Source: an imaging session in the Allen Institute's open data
# Same picture, different glance: how eye movements shape responses in mouse visual cortex

A mouse trained to lick whenever a picture changed was given eight pictures it had never seen, and it hardly played. It caught 4 of the 336 scored changes, no better than chance. For an hour it ran, rested and moved its eyes while the pictures flashed on.

Its primary visual cortex registered the changes anyway. The surprise is that it also responded more strongly when the picture stayed the same and the eye had moved. A shift of gaze of a few degrees altered which neurons a picture recruited, and it gave half to two-thirds of the boost that a real change did. For these cells, "the same picture again" may mean the same picture on the same patch of retina, although a general rise in sensitivity after eye movements could also explain the boost.

## The circuit and the experiment

The 155 neurons described here are excitatory cells 175 micrometres deep in primary visual cortex, in layer 2/3. It is well established that such cells each analyse a small region of the visual field, their receptive field. They take input from layer 4 and from their neighbours, and send sparse, selective signals to higher visual areas. Local inhibitory cells and the animal's arousal regulate how strongly they respond.

The cells belonged to a four-month-old female and carried the calcium indicator GCaMP6f, imaged 31 times a second while she was head-fixed on a running disc. A natural picture appeared for 250 ms, followed by 500 ms of grey. It repeated several times and then changed to another. About 4% of flashes were omitted. Five minutes of grey screen came before and after the hour of pictures, and a short film, shown ten times, ended the session.

"Response" below means the summed size of sharp calcium events, which mostly reflect bursts of spikes. "Brightening" is the rise in a cell's fluorescence, which includes signals too small to count as events. Ranges in brackets are 95% confidence intervals. The eye camera was uncalibrated, so all angles are approximate.

The basic pattern was the usual one. Pictures drove 119 cells (77%), and 81 of these answered only one or two of the eight. An average flash evoked events in just 4.5 cells, and the typical responsive cell answered its best picture on 10% of flashes. One exceptional cell supplied 24% of all activity during the flashes; it is left out of the population averages.

## Eye position helps decide which cells answer

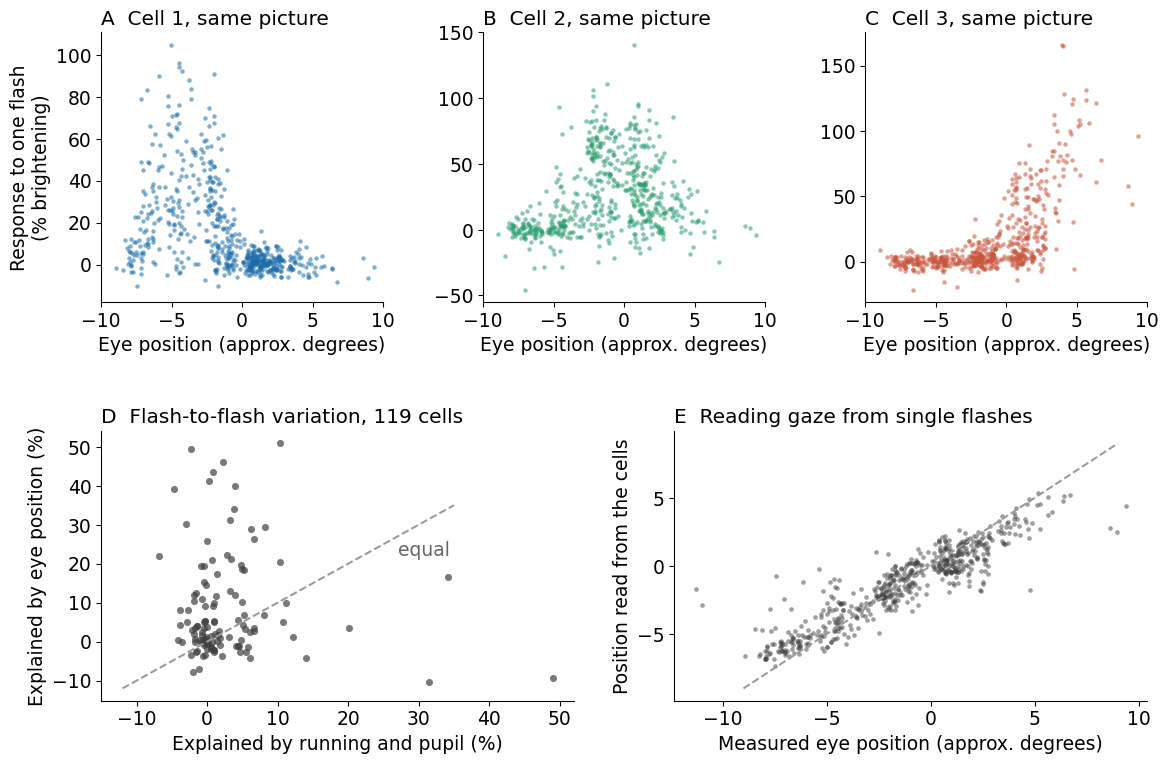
Part of that unreliability came from where the mouse was looking. The eye ranged over about 13° horizontally and 3° vertically. In 83 of the 119 responsive cells, horizontal eye position predicted the response to the best picture, beyond what running, pupil size, repetition and elapsed time could predict. The typical responsive cell answered 20% of flashes when the eye was in the fifth of positions that suited it best, and 3% in the fifth that suited it least.

Cells in the same small field wanted different positions. Panels A to C show three strong examples responding to one picture: one fired with the eye to one side, one near the centre, and one to the other side. Averaged over cells, eye position predicted 8% of the flash-to-flash variation on held-out trials, against 3% for running and pupil size together (D). It predicted over a quarter in 14 cells, and 51% in the best, but only about 3% in the median cell. Most variation in most cells remained unexplained.

The population therefore carried a record of gaze. For the most effective picture, activity on a single flash gave the eye's position with a median error of about 1° and a correlation of about 0.9 (E). The other pictures gave correlations of 0.31 to 0.75.

A signal reporting the eye's angle in the orbit should favour the same position whatever is on the screen. These cells behaved otherwise. Among 49 gaze-dependent cells that answered at least two pictures, the profile of preferred positions was reproducible for one picture (median correlation 0.85) and barely carried over to another (0.17). When a flash was omitted, the population revealed nothing about gaze. Sideways movement of the brain did not account for the effect.

The probable mechanism is simple. Turning the eye slides each receptive field across the picture, bringing a suitable edge or patch into it or out of it. A preprint on marmoset visual cortex (Ressmeyer and colleagues, 2026, bioRxiv) likewise traces much of the response variability to small eye movements. Here the idea remains an inference, because receptive fields were not mapped.

## A saccade partly restores the response to a repeated picture

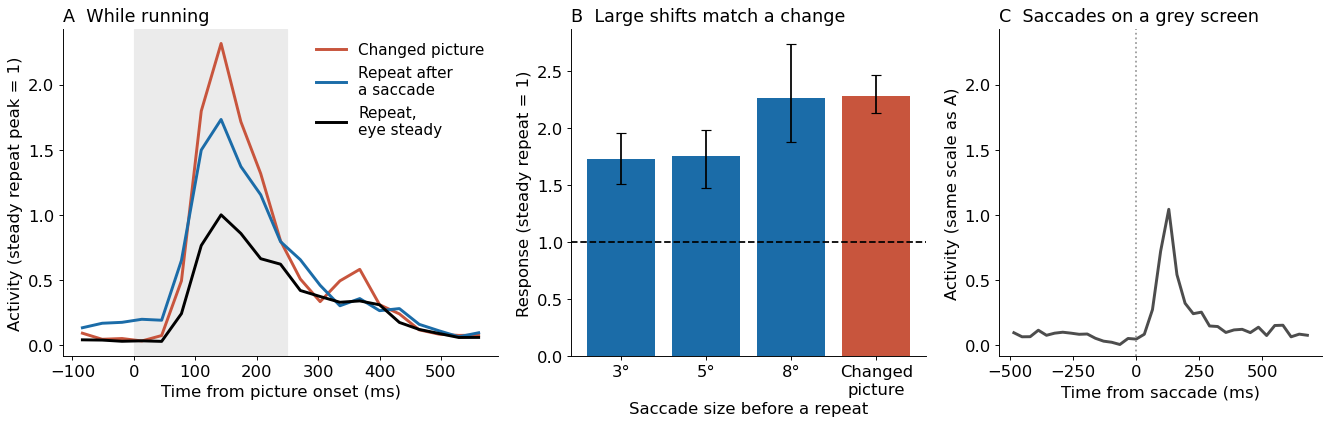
The mouse made 507 saccades, or rapid eye jumps, during the pictures, with a median size of about 5°. They came 16 times a minute during running and twice a minute at rest. On 233 occasions the eye jumped during the grey gap between two flashes of the same picture, so the picture returned at a new place on the retina.

Allowing for running and for which picture was shown, the population's response while that picture was on was 1.9 times (1.7–2.1) its response to a repeat seen with a steady eye. A real change of picture gave 2.3 times (2.1–2.5). The largest third of saccades, around 8°, could not be told apart from the real change (B), although the dependence on size was weak and uncertain. Within running periods alone, the factors were 1.7 for a saccade and 2.0 for a change (A). Measured as each cell's average brightening, both effects were smaller, 1.3 and 1.6, so that a saccade added half as much as a change.

A wave of arousal explains little of this. The flashes just before and just after were raised only 1.2-fold, and allowing for acceleration, brain movement and the eye's landing position left a factor of 1.8. Nor was the extra activity simply a response to the movement. It was timed to the picture, and was about as large when the eye had jumped 0.3 to 0.45 seconds earlier as when it had only just moved. Three-quarters of it came from the 18% of cells that responded to the onset of that particular picture.

Earlier work on this task proposed that the cortex holds the last picture in temporarily weakened synapses, so that a different picture stands out by using rested ones (Hu and colleagues, 2021, PLoS Computational Biology). If those synapses serve fixed places on the retina, a saccade should also deliver the picture through rested inputs. That fits what happened here.

The most direct test of this idea was inconclusive, however. A cell should gain most when a saccade brings the eye from a position that did not suit it to one that does. This held in 25 of 38 testable cells, short of statistical significance, and responses still rose about 1.7-fold when both positions suited the cell. A brief boost in visual sensitivity after every saccade could therefore account for much of the effect.

## A few cells fire after saccades with no picture present

On the plain grey screen, 124 saccades were followed on average by a brief burst of population activity, peaking about 130 ms later (panel C above). Seven cells responded reliably, and two of them supplied about half of the burst. Some were strongly directional. One fired after 95% of saccades in one direction and 13% in the other. No picture excited this cell, yet two-thirds of its activity during the hour of pictures came just after saccades. Removing the saccade-driven cells left the renewed picture response intact, at 1.8-fold.

Electrode recordings have shown that mouse visual cortex receives a direction-specific, non-visual saccade signal from the pulvinar, a thalamic nucleus (Miura and Scanziani, 2022, Nature). Two-thirds of the neurons in that study responded to saccades on grey. These seven could be the strongest recipients of that signal. However, their delay resembles an ordinary visual latency, and the edges of the screen also sweep across the retina during a saccade. This session cannot separate the two sources.

## One responsive cell in six fires after the picture vanishes

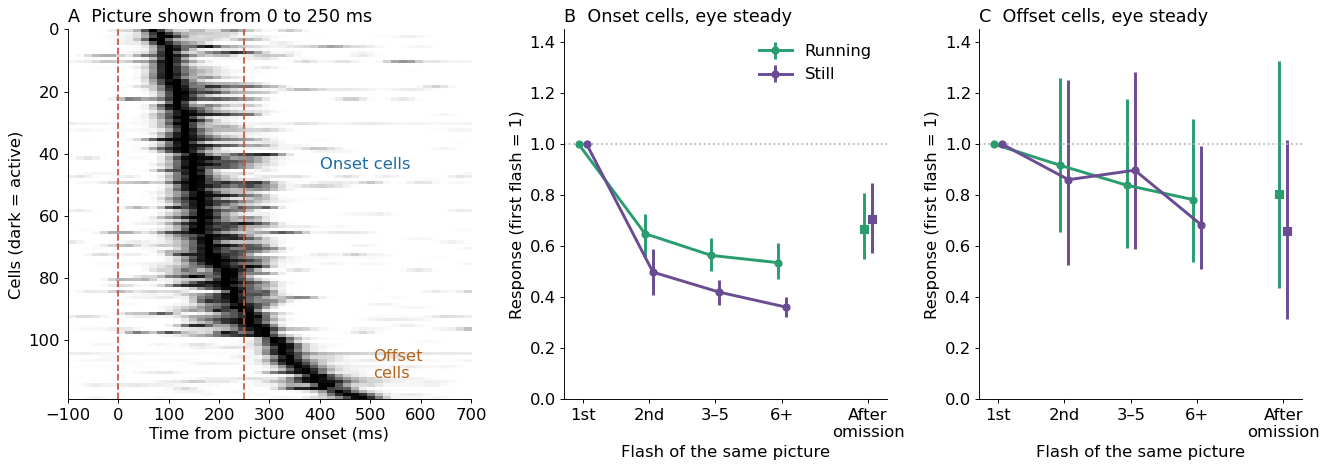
At their best picture, 98 cells fired mainly while it was on, peaking at a median of 155 ms. Another 20 gave more than 80% of their response after it disappeared, peaking about 110 ms into the grey. One cell was intermediate. Peak times formed a nearly continuous sequence (A), but the division was stable: 118 of 119 cells fell on the same side in two separate halves of the trials.

Offset cells needed the picture and did not simply keep time with the rhythm. The exceptionally active cell was one of them. It fired after 92% of flashes of its picture, and after only 1 of 27 omissions of that picture. The disappearance is the likely trigger, but because every flash lasted the same time, a long-delayed response to the appearance cannot be excluded.

Being an offset cell depended on the picture. Fourteen of the 20 gave an onset response to some other picture, while only one also did so to its best picture. A plausible explanation is contrast polarity. A cell that wants more light in part of its receptive field can get it from a bright patch appearing, or from a dark patch giving way to grey.

The two kinds of response treated the recent past differently (B, C). The median onset cell responded about twice as strongly to a changed picture as to a repeat. For the median offset cell the factor was only 1.1, although the difference between the groups was less certain in average brightening than in events. Offset responses also gained little from a preceding saccade (1.1-fold), but they gained more from running, 3.4-fold against 1.8-fold. News that a picture had changed was thus carried mainly by the first wave of activity. One guess is that the arrival of grey is never new, since it happens after every flash, and so its inputs are never fully rested.

## At rest, repetition weakens the most active cells further

Running nearly doubled the population response even when the eye stayed put, by a factor of 1.9 (1.7–2.2). Speed made little difference once the mouse was moving. A single flash of activity identified which of the eight pictures was showing 85% of the time during running and 70% at rest.

State also changed the effect of the previous flash (panel B above). With the eye steady during running, onset cells fell to 65% of their first response on the second flash, and to 54% from the sixth onward. At rest they fell to 50% and then 36%. The resting circuit was quieter, but a change stood out more against its repeats. This difference came mainly from the more active cells, and it was not detectable when every responsive cell was given equal weight.

Recovery began quickly. One omitted flash, which lengthened the gap from 0.5 to 1.25 seconds, lifted the resting response to 71% of a first flash. During running it reached 67%. No cell responded reliably to the omission itself, and population activity stayed at its grey-screen level. After a change, the identity of the preceding picture mattered little, apart from a hint that one of the eight weakened its successors by a third.

These results suit a local, largely picture-specific fatigue that partly clears in about a second, with no need for an expectation signal in these cells. Running might mask the fatigue by lifting weakened inputs back above spike threshold. Its enhancement of visual responses is well known, but the usual explanation, release from inhibition, is disputed because several inhibitory cell types also become more active (Pakan and colleagues, 2016, eLife).

## The fading response is only partly a candidate for familiarity

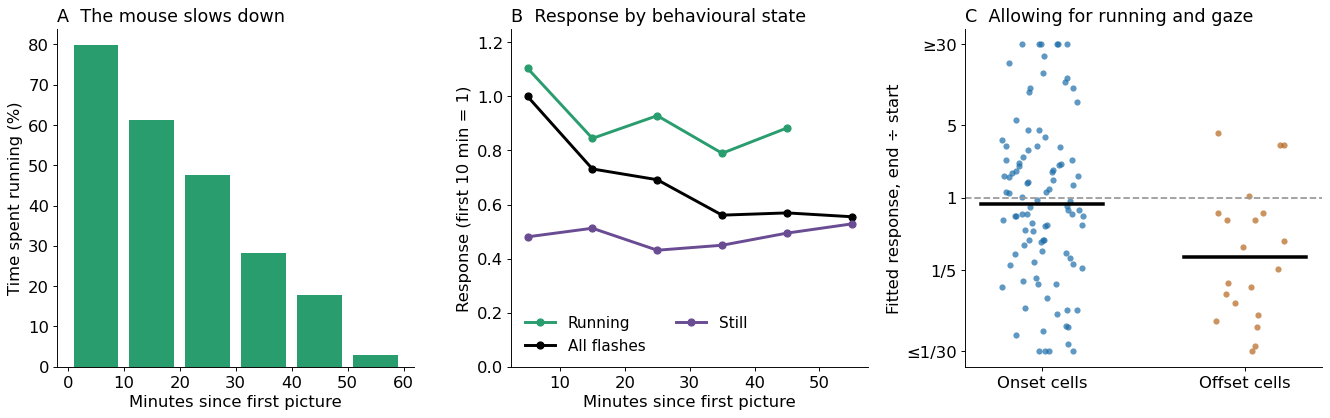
Novel pictures are known to drive these cells more strongly than familiar ones (Garrett and colleagues, 2020, eLife). This was the mouse's first hour with these pictures, and with all eight weighted equally, the response in the last ten minutes was 55% of that in the first ten. It is tempting to read this as familiarity forming.

But running fell from 80% of the time to 3% over the same period (A), and the pupil narrowed. At rest, the event response was flat: 0.48 at the start and 0.53 at the end, on the scale of panel B. During running it dropped after the first ten minutes and then held roughly level. Allowing for running, pupil size and saccades reduced the fitted start-to-end decline from 59% to 31% (14–48%).

Some loss remained. The very first series of flashes of each picture evoked about 1.5 times the response seen in the rest of the first ten minutes, although free rewards were also given at the start. Average brightening declined even at rest, by up to 45%. The loss was also uneven (C). With running and gaze allowed for, the median onset cell kept 87% of its response across the hour, and the median offset cell kept 26% (roughly 10–55%). Cells varied widely, however, and this gap was not statistically clear within running or rest alone. How much a cell weakened from flash to flash did not predict how much it faded over the hour.

General exhaustion is unlikely. Resting brightness was stable in the typical cell, and the closing film drove activity at least as high as the first pictures had. Slow drift of the focal plane is harder to exclude: cells that dimmed relative to their surroundings tended to lose response (correlation 0.29), though offset cells dimmed no more than onset cells. Without familiar pictures for comparison, the remaining decline cannot be assigned to learning.

## Suppressed cells and silent cells

Four cells were reliably suppressed by the pictures. With the eye steady, their activity during a flash fell to 7–30% of its level in the preceding grey. It was also lower than during omissions, so the picture itself quietened them, perhaps by recruiting local inhibitory cells or by withdrawing excitation. The strongly directional saccade cell was one of the four. Four is a minimum, because most cells were too quiet on grey to reveal a decrease.

Of the 36 cells that no picture excited, 21 responded at consistent moments in the film. Only 15 cells, 10% of the total, were excited by neither, and that number fell to three when weaker brightening during the film was counted. A cell's activity during the pictures did not predict its activity during the film (correlation −0.03). Most apparently unresponsive cells had probably just not been shown their feature. Cells that never fired would have escaped detection altogether.

## What this says about detecting change

In this one mouse, layer 2/3 marked changes of picture while the animal almost never reported them, so the signal needs neither a lick nor a reward. The size of that signal was ambiguous, however. A saccade gave a repeat half to two-thirds of the boost of a real change, and running roughly doubled the response as well.

A downstream area that simply watched for a surge of activity would often be misled by the animal's own movements. To detect changes in the world, it would have to read which cells were active, or know that the eye had just moved. The few saccade-driven cells might help supply that knowledge, but most of them also answered pictures, and whether the brain uses them this way is a guess.

